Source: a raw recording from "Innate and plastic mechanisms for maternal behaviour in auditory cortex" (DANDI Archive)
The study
Isolated mouse pups emit ultrasonic distress calls, and virgin females can learn to retrieve them while co-housed with a mother and litter. The authors imaged calcium in excitatory or inhibitory auditory cortex neurons of female mice during tones, pup calls and altered calls, to ask how much call sensitivity is innate and how experience and oxytocin shape it.

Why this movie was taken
It is one of many recordings made to compare sound responses across cell types, sounds and pup experience. It shows left auditory cortex in vivo in a pup-experienced (co-housed) virgin C57BL/6 female. Two-photon imaging of a calcium indicator (name not recorded) in inhibitory neurons; a cell brightens as calcium rises with firing. Pitch-shifted versions of a pup call were played; the session name suggests call 71b, listed as prototypical, shifted by 3, 6 and 9 semitones (our reading). Sound times are not stored, so changes cannot be tied to a sound. One grey panel, 230 frames about 0.26 s apart, 0 to 58.62 s, from raw frames 377-610 of 980. Five-frame running mean (1.3 s) and 1.1 px smoothing blur brief events; fine flicker is photon noise. Fixed contrast; no motion or bleaching correction; scale unknown; may be rotated or mirrored. The excerpt was not chosen for its content and may be uneventful.

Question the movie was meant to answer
Do inhibitory neurons in the auditory cortex of an experienced virgin change calcium while pitch-shifted pup calls are played, and if so which cells?

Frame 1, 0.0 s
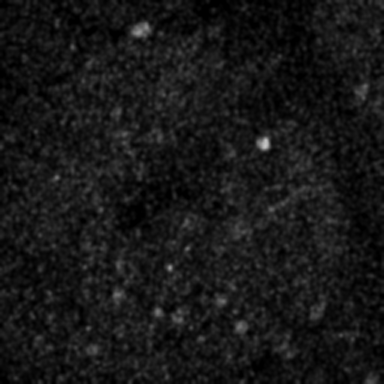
Inhibitory neurons of the left auditory cortex are the only cells reporting here. They are a minority in mouse cortex, generally about a tenth to a fifth of neurons, which fits the few scattered cell bodies in view. In other work, these GABA-releasing cells set the gain, timing and frequency tuning of their excitatory neighbours, and pup experience and oxytocin can shift the balance between inhibition and excitation. When such a neuron fires, calcium enters through voltage-gated channels and binds the indicator, so fluorescence rises quickly and decays more slowly as calcium is pumped out. The experiment asks whether pitch-shifted pup calls still engage these cells in a female that has lived with pups, which would suggest how broadly her inhibitory network accepts a call.

At the start most of the network looks quiet or weakly labelled. Two well-separated somata are clearly brightest, while a loose cluster of dimmer somata barely rises above the neuropil, where a thin, faint process, probably a dendrite or axon, runs. Dark, signal-poor patches are probably blood vessels or unlabelled tissue. One frame cannot tell whether the two bright cells are firing, hold high resting calcium or simply express more indicator; changes over time must decide.

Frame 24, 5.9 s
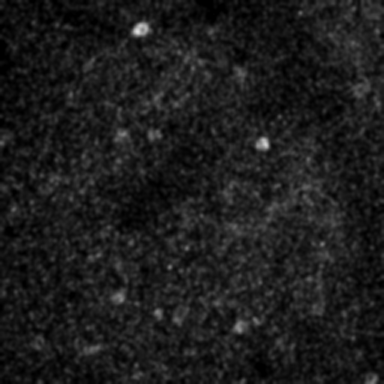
Activity across these inhibitory neurons is uneven, and for most of this interval there is no network-wide calcium rise. The bright soma near the dark upper edge first dims, then climbs from about 2 s to roughly two and a half times that low by 5.6 s, as expected if its firing has increased and calcium enters faster than it is pumped out. The other bright soma strengthens from about 2 to 4.6 s, then falls back to its starting level by 5.6 s, so the two cells overlap at first and then part. One of a faint pair of somata roughly doubles by about 4.4 s and then fades, a small transient of its own.

In the last half second the neuropil, the felt of inhibitory dendrites and axons between the cell bodies, begins to lift. Unlike the somatic changes it is broad, so many processes may be taking up calcium together. The upper cell now shows a bright rim around a darker centre, as expected if the indicator fills the cytoplasm but is excluded from the nucleus. A slight shift in focal depth could contribute to such changes of outline, but it would not readily brighten one cell and dim another.

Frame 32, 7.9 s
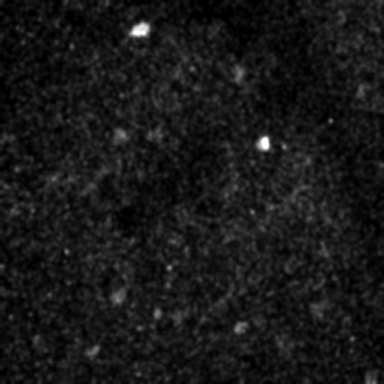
The neuropil goes through a brief, broad calcium rise, the clearest population event so far. It began just before 5.9 s, peaks about 6.7 s and has almost gone by 7.9 s, lifting the whole field by about 40% and the region around the second bright cell by about 60%. The opposite flank and the dark vessel-like patches change far less, so this is not a simple change of illumination. The indicator is in inhibitory neurons, so the signal probably comes from calcium in many of their dendrites and axons at once. A rise of about two seconds, part of it added by the 1.3 s averaging, is what a volley of sensory input would produce, though one event cannot show that a sound caused it.

The two bright cell bodies follow a different course. The second is at a low at 6.4 s, during the neuropil rise, and then doubles by 7.7 s; the upper one climbs from about 340 to 565 intensity units between 6.1 and 7.7 s. A small body between the two bright cells and one of the paired somata brighten with them, and a thin process pointing toward the upper soma sharpens. Several cells therefore probably raise their firing together about a second after the neuropil peak, while most of the lower cluster stays unchanged.

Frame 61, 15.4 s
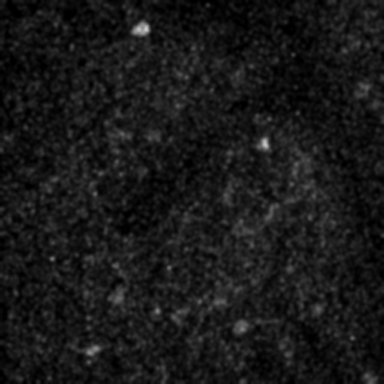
The two brightest inhibitory neurons dip together and then separate, while the neuropil stays near its resting level. The upper cell falls by about half to a low near 11.3 s, recovers to a peak at 13.8 s and dims again by 15.4 s. The second peaks at about 9.5 s, dips at 11 s, partly rebounds by 12 s and then declines, most steeply after 13.8 s, to about half by 14.8 s. If these are calcium signals, both cells slowed their firing near 11 s, so some drive may be shared, but their later courses differ as expected from partly separate inputs or different inhibitory subtypes.

At 13.3–13.8 s thin processes appear on both sides of the upper soma just as it brightens, then fade with it. They point toward the cell and may be its dendrites filling with calcium during firing, although the connections are not resolved. By 15.4 s a branching process in the neuropil and a thin process beside a lower soma become visible while the second cell narrows to a core, so a small change of depth could add to its decline. None of these somatic changes comes with a neuropil rise, so they look like ongoing rather than network-wide activity.

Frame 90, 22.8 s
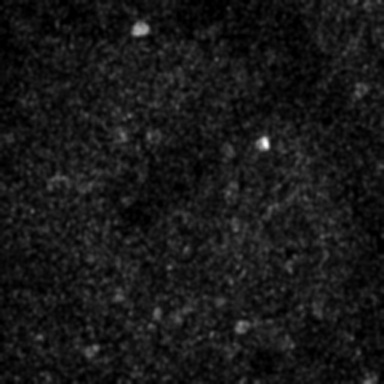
The neuropil rises again, peaking at about 16.8 s, ten seconds after its rise near 6.7 s. It is smaller this time, about 20% across the field and 30% around the second bright cell, and is gone by 18.2 s. The branching neuropil process sharpens with it at 16.6 s, as expected if that process is one of the structures taking up calcium. The repeated, broad shape suggests a common input; an evenly repeated sound would fit, but two events do not establish an interval.

The upper soma then goes through two bouts in close succession, peaking at 17.9 s and 20.7 s with a partial dip at 19.5 s. One of the paired somata triples over the first bout and brightens again with the second, the small body between the bright cells does the same, and a thin process angled toward the upper soma is clearest at 17.9 s. Such parallel changes suggest that these cells and processes were excited together. The second bright cell stays low through the first bout but roughly doubles by 21.0 s with the upper cell's second peak, then outlasts it by about a second. Its drive is therefore partly shared and partly its own, and recruitment is wider than the two bright cells.

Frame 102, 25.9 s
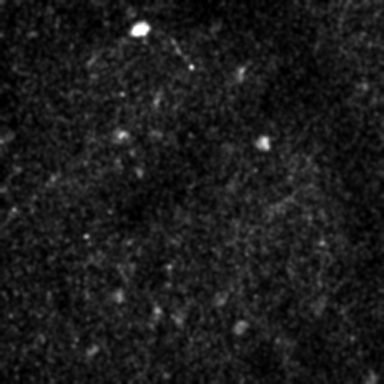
The upper inhibitory neuron starts its strongest bout yet, and several other labelled structures brighten with it. Both bright cells first dim to lows at 24.1 s, as expected if firing has slowed and calcium is being cleared. From 24.6 s the upper soma climbs about two and a half-fold to 25.6–25.9 s, and the second roughly doubles. One of the paired somata and the small body between the bright cells rise with them, while the other paired soma and most of the lower cluster change little. Recruitment is therefore selective. Shared excitatory input or a change in arousal could drive it.

Two thin processes pointing toward the upper soma appear slightly ahead of its peak, and one ends at a bright bead, perhaps a dendritic swelling or a branch turning out of the plane. These are largely the structures that brightened with this cell near 17.9 s, so a recurring group of co-active cells and neurites is a reasonable reading. Thin neurites fill and empty faster than a soma, which would explain their small lead. A shift in depth could also bring several structures up together, but the unrecruited somata and the vessel-like shadow keep their appearance, which argues against a large one.

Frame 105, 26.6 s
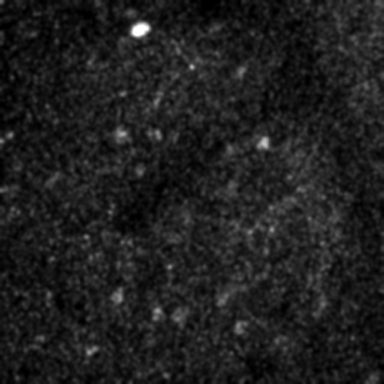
The neuropil is rising for the third time, already about 50% above rest around the second bright cell by 26.6 s. This lift began near 25.9 s and the earlier two near 5.4 and 15.6 s, so the events start about 10.2 s apart. Other recordings in the same dataset, from several mice, show neuropil rises at the same interval and the same position within it. Spontaneous activity would not keep such a clock, so this is probably the network's response to the played sounds, although the sound times themselves are not stored. In visual cortex, neuropil responses were more reliable than those of neighbouring cell bodies [PMC5519560], which fits how clear this shared signal is.

The upper soma stays near the display limit, so a further rise could be hidden, while the second bright cell falls by about a third as the neuropil rises. One paired soma peaks at 26.1 s and then dims. The two thin processes pointing toward the upper soma fade while it stays bright. Thin neurites have more membrane for their volume and clear calcium faster than a soma, so this is expected if they belong to the cell; a small focal shift could add to it.

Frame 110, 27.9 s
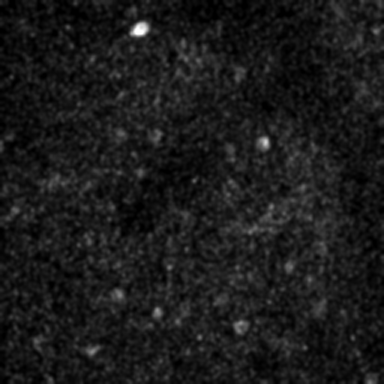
The neuropil rise reaches its peak at about 26.9–27.1 s, roughly 40% above rest across the field and 60% around the second bright cell, and has largely decayed by 27.9 s. Beads on the branching neuropil process are brightest at the same moment, 27.1–27.4 s, and then fade. They are probably varicosities or branch points of inhibitory neurites filling with calcium as part of this probably sound-driven response, which is densest just where they lie.

The cell bodies do not simply follow it. The upper soma, already in a bout before the neuropil rose, drops by about a quarter to 27.6 s and then turns up again. The second bright neuron falls to its lowest level so far at 27.4 s, close to the neuropil peak, and begins to recover. It was also low near the peaks at 6.7 and 16.8 s, a hint that input arriving with the sound might briefly inhibit this cell, but its fall here had already begun and three cases could be chance. The brighter of the paired somata fades as expected once its recruitment has ended. A dim soma emerges below the branching process and the second neuron becomes rounder, so a small depth change may also contribute.

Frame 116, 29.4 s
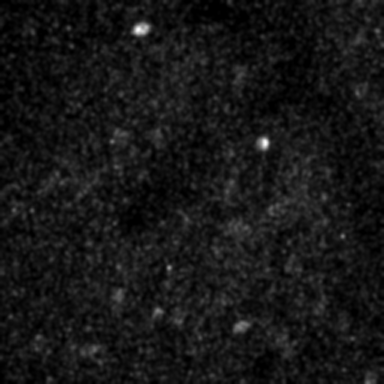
The network returns to rest after the neuropil rise, and the two bright inhibitory neurons go through a short overlapping rise before both wane. The upper soma recovers to a lesser peak at about 28.4 s and the second climbs from its low at 27.4 s to about 28.7 s. One paired soma and the small body between the bright cells brighten slightly at the same time. From 28.9 s both bright cells dim, the upper one faster, losing about a fifth of its signal by 29.2 s. Spiking has probably slowed enough in both for calcium clearance to win. This is therefore not an exchange between them, and gives no support to one cell inhibiting the other.

The neuropil falls back to its resting level as the cells brighten, so a general brightening cannot explain their rise. The branching process and its beads fade with it, as expected if their calcium was part of the same brief response. A dim soma below that process briefly shows a short, tapering extension, probably a proximal dendrite, at 28.2–28.4 s. The changing outline of the dim cells leaves room for a small shift in depth.

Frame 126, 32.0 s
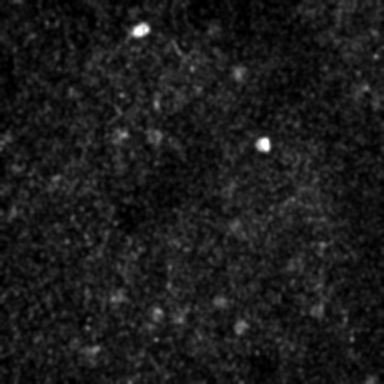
The two brightest inhibitory neurons fall and rise together. Both dim through about 30.7 s, as expected if spiking has slowed and calcium is being cleared. The second recovers clearly by 31.2 s; the upper one lags slightly, making its main jump between 31.5 and 32.0 s, when both are near the display limit. Each has roughly doubled. The neuropil lifts only slightly, by about 14% across the field near 32 s, and does so midway between the regularly spaced larger rises, so this bout probably reflects ongoing drive such as a change in arousal rather than the repeated event that lifts the neuropil.

By 32.0 s the thin process near the upper soma with its bead, both paired somata and several small bodies brighten with it, much as at 25.9 s. The same group has now come up with the upper cell several times, which fits a set of cells and neurites sharing input. A returning focal plane could also bring structures up together. Here a dim soma beside the second neuron fades while they brighten, so a small depth shift may contribute, but the tissue background keeps its pattern and a large shift is unlikely.

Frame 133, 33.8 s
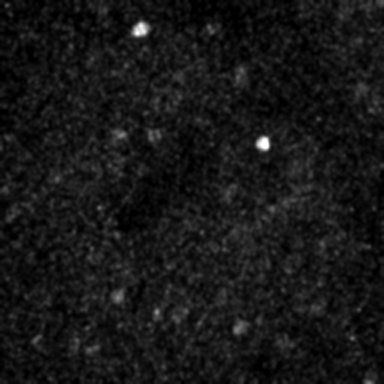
The two brightest inhibitory neurons peak together at about 32.4 s and then separate, the second staying high while the upper begins to decline. The second remains near the display limit throughout, so its firing probably continues. The upper holds through about 33.3 s, then falls to about four fifths of its peak by 33.8 s and becomes rounder and less uniform, so its spiking is probably tapering first.

The smaller members of the active group decline with the upper cell. The small body between the bright cells and one paired soma reach their highest level near 32.8–33.0 s and then fade, and the thin process and its bead fade earlier than the soma, as expected if thin neurites clear calcium faster. These are convincing transients in dim structures, so activity is not confined to the two bright cells. The other paired soma appears as a faint ring, its nucleus dark, and a lower-cluster soma fades as a slanting process appears beside it; these could be small depth changes. The neuropil is back at rest, so nothing here suggests a network-wide response.

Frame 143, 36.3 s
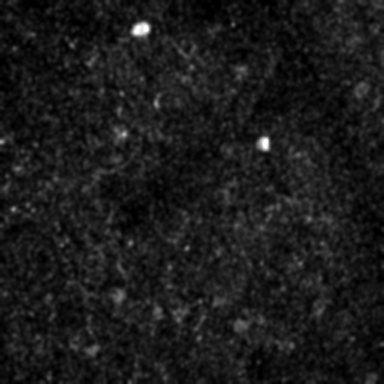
The two brightest inhibitory neurons dip and recover together. The upper soma falls by about two fifths to a low at 35.1 s and then doubles by 36.3 s. The second loses about a third of its signal by 35.3 s and regains about half of that loss. If this is calcium, firing slowed in both long enough for clearance to win, then resumed, more strongly in the upper cell. Shared drive with different weight in each cell would explain this.

As the upper soma brightens, a forked process near it, a thin crescent between it and the paired somata, one paired soma and scattered spots all come up with it, while the other paired soma dissolves. The crescent may be a bending neurite or the rim of a soma. Similar structures rose with this cell at 17.9, 25.9 and 32.0 s. The repeated coincidence supports a group of cells and neurites excited together; the fading soma shows that a small depth change may also be involved. The neuropil is just starting to lift at 36.3 s, but the somata began their rise about half a second earlier, so the somatic bout is not simply a consequence of the event that lifts the neuropil.

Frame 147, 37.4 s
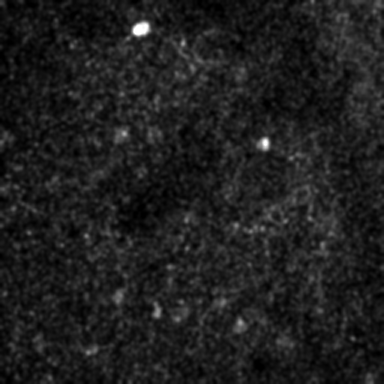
The neuropil rises for the fourth time, peaking at 37.1–37.4 s, about 35% above rest across the field and 45% around the second bright cell. The peaks so far, near 6.7, 16.8, 26.9 and 37.3 s, keep to an interval of about 10.2 s, which spontaneous firing would hardly do. The network is probably answering each playback, although which pitch-shifted call was played is unknown. A row of beads in the neuropil below the second neuron emerges at 36.6–36.9 s and persists as the neuropil climbs. They lie where the earlier neuropil rises were also strong, so they are probably swellings along an axon or a beaded inhibitory dendrite filling with calcium.

The two bright cell bodies part during this response. The upper one, in a bout that began before the neuropil rose, stays near the display limit. The second loses about a quarter of its signal between 36.9 and 37.4 s and shrinks to a bright core. Its spiking may have slowed; it was also low near each earlier neuropil peak, so a pause timed to the sound is possible. The crescent fades while the forked process near the upper cell stays clear, so a small change of depth may add to these differences.

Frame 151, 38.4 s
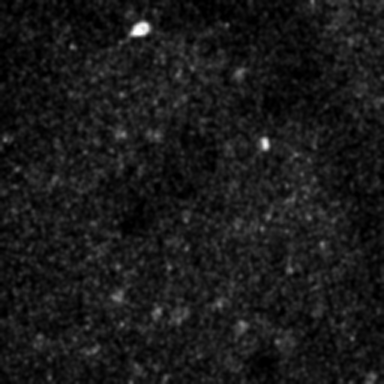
The probably sound-driven neuropil response decays while the upper inhibitory neuron keeps its calcium high. The neuropil falls most of the way back to rest by 38.4 s, and the row of beads below the second neuron fades with it, as expected if their calcium was part of the same response. The upper soma changes by only a few percent about 2 s into its bout, so continued firing probably still offsets clearance, and its signal clearly does not follow the neuropil.

The second neuron reaches a low at 38.1 s, about three quarters of a second after the neuropil peak, with a narrow bright core, and is just beginning to recover by 38.4 s. It has now been low close to each of the four neuropil rises, which keeps brief inhibition by the sound possible, though the narrowing also fits a changing optical slice. The forked process near the upper soma fades by about 38.1 s while the soma stays bright; faster clearance in thin neurites would produce this, as would a small depth shift. The soma tapers at one end into a thin process, probably a proximal dendrite.

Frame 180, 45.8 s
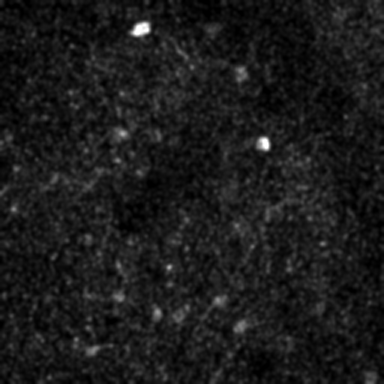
Both bright inhibitory neurons share the longest bout so far, and other cells join them. The second soma recovers from its narrow core to a full, bright body by 39.9 s and reaches its highest level so far at 41.7 s; the upper, already high, peaks with it at 39.9–41.5 s. One paired soma nearly triples, to its highest level so far, at 41.7 s. A soma in the lower cluster more than doubles by about 42.2 s, also its strongest transient so far. Firing was probably raised in several cells for seconds, with shared excitation or arousal as possible causes. The neuropil stays near its resting level through 43 s, so this large somatic event is not one of the regularly spaced, probably sound-driven network rises.

The decline differs between cells. The upper neuron falls steeply to a low at 44.0 s and has recovered by 45.8 s, with the small body between the bright cells, the brighter paired soma and a thin process nearby. The second declines slowly, is still about 60% of its peak at 44.5 s and barely takes part in that recovery. Slower calcium clearance or longer firing could explain this, and it shows that the second cell is only loosely tied to the upper cell's group.

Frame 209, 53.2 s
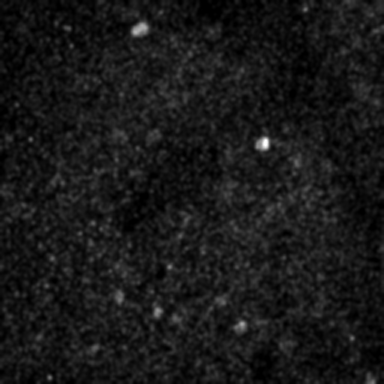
The expected fifth neuropil rise is weak, and the bright inhibitory neurons then go through another large joint bout. At 47.6 s, on the 10.2 s schedule of the earlier rises, the neuropil lifts only about 16% across the field, hardly more than its unscheduled changes. A less effective sound, adaptation or ordinary variation between trials could explain this. The second bright neuron falls by half to a low at 48.1 s, as it did near the earlier rises, while one paired soma and a lower soma brighten briefly and modestly.

After its dip at 47.1 s the upper soma climbs from 48.6 s to its highest level so far at 50.7 s. The second starts about half a second to a second later and also peaks at 50.7 s. The brighter paired soma and the small body between the bright cells rise with them, and thin processes on both sides of the upper soma and the crescent sharpen about a second earlier, at 49.7 s. By then the neuropil is back at rest. Shared excitation reaching this group of cells is the simplest reading, and faster filling of thin neurites would explain their lead; a small focal shift could still exaggerate it. By 53.2 s the upper cell has dimmed to less than half its peak, and the second keeps a bright core.

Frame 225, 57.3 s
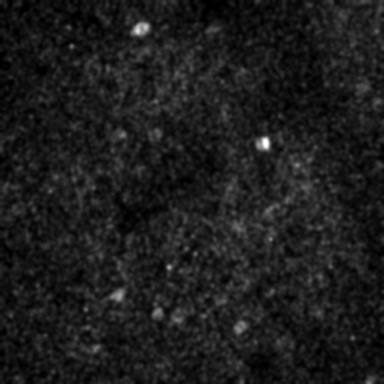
The two brightest inhibitory neurons part again, the upper one going through a moderate bout while its neighbour dips. The upper soma reaches a low at 53.8 s, doubles by 55.3 s to about two thirds of its strongest level, holds through 56.3 s and dims by 57.3 s. The second fades to a low at 55.3 s, then recovers by 57.1 s as the upper wanes. Opposite courses like this suggest that the second cell receives partly separate input.

The thin processes on both sides of the upper soma, the small body between the bright cells and the brighter paired soma come up with this bout too, most clearly at 54.5–56 s, though less than at 50.7 s. The upper cell's group therefore rises together again, in proportion to a smaller bout. From about 56.6 s the neuropil lifts once more, on the 10.2 s schedule, and by 57.3 s the branching process is visible again, so a sixth, probably sound-driven response is beginning. The upper soma is falling at that moment and shows a rim around a darker centre, its nucleus. A lower soma peaks briefly at 56.8 s and gains a tapering process; it may be recruited or move slightly in depth.

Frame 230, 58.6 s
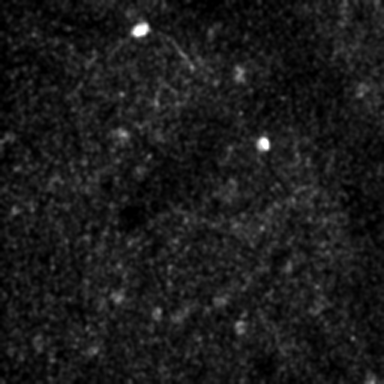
The sixth neuropil rise peaks at 57.9 s, about 30% above rest across the field and 45% around the second bright cell, and begins to fall by 58.6 s. It again keeps the 10.2 s schedule, and the branching neuropil process brightens and fades with it, so it is probably another response of inhibitory dendrites and axons to the played sound. The second bright neuron is at a low at 57.9 s, close to the peak, as it was near every earlier rise, and then climbs by nearly half.

The upper soma stays flat through 57.9 s, then rises by about two thirds by 58.6 s. The thin, bead-tipped process beside it, one paired soma and the small body between the bright cells brighten with it, as in earlier bouts. The process emerges about a quarter to half a second before the soma clearly brightens. Thin neurites change calcium faster and can also be driven locally by synaptic input, so this lead does not exclude their belonging to the cell, and the 1.3 s averaging makes it uncertain; a small depth change is also possible. The joint somatic rise follows the neuropil peak here, but at other scheduled rises the upper cell was already in a bout or was falling, so it cannot be called a reliable response to the sound.

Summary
Cortical inhibitory neurons release GABA to control how strongly and when their excitatory neighbours fire. Their own spikes and synaptic inputs let in calcium, which brightens the indicator until pumps clear it. Two kinds of activity are mixed here.

The first is regular. The neuropil, formed by the dendrites and axons of the labelled inhibitory cells, rises for about two seconds near 6.7, 16.8, 26.9, 37.3, 47.6 and 57.9 s, every 10.2 s. The peaks are about 42, 19, 42, 35, 16 and 32% above rest across the field, strongest on the flank around the second bright cell and weak in vessel-like patches. A branching process and its beads brighten with it.

The second is irregular. The upper bright soma has bouts lasting seconds, strongest near 18, 26, 41 and 51 s. One paired soma, a small body between the bright cells, two thin processes and scattered spots rise with it. The second bright cell joins some bouts, near 8, 32, 41, 50 and 58 s, but is low or falling in others, near 18 and 55 s.

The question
The movie gives a probable yes for the inhibitory network as a whole, but not for named cell bodies. Sound times are not stored, so the link is inferred: the neuropil rises keep one interval, and four other recordings of the dataset, spanning this mouse and three others, show rises at the same interval and phase, while one recording does not. Spontaneous firing would not share such a clock. The rises of 6.7, 26.9 and 37.3 s are the clearest; that of 47.6 s is marginal.

No soma follows the schedule reliably. The upper cell rises around four of the events, but falls around the other two, and its largest bouts at 41 and 51 s come while the neuropil is quiet. Whether the weaker rises belong to particular pitch shifts, to adaptation or to chance cannot be judged, nor can the effect of pup experience.

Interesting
1. The shared neuropil signal is regular while cell bodies are not. Many weakly driven neurites could add up to a clear response that no single cell shows, or the responding somata could lie outside this plane. In visual cortex, neuropil was also more reliable than neighbouring cells [PMC5519560]. Confidence that the rises are sound-driven is fairly high; confidence on their source is low. Aligning the full recording to the stimulus file, with silent trials, would test it.

2. The upper cell's group of somata, processes and spots rises together. Shared input or arousal could do this; in auditory cortex, arousal raises some somatostatin cells and lowers others [PMC10216262]. Axial movement is the rival, since shifts of a few microns change small structures most [PMC7318612]. The rest of the tissue looks the same whether the upper cell is bright or dim, which argues against a large shift but not a small one. Confidence in co-activation is moderate. A structural marker, with pupil and running records, would separate these.

3. The second bright cell is at a low within about 0.7 s of all six neuropil peaks, which could mean brief inhibition by the sound. It has other lows, and its average drop is no larger than at many other times, so confidence is low. More trials aligned to sound would decide.

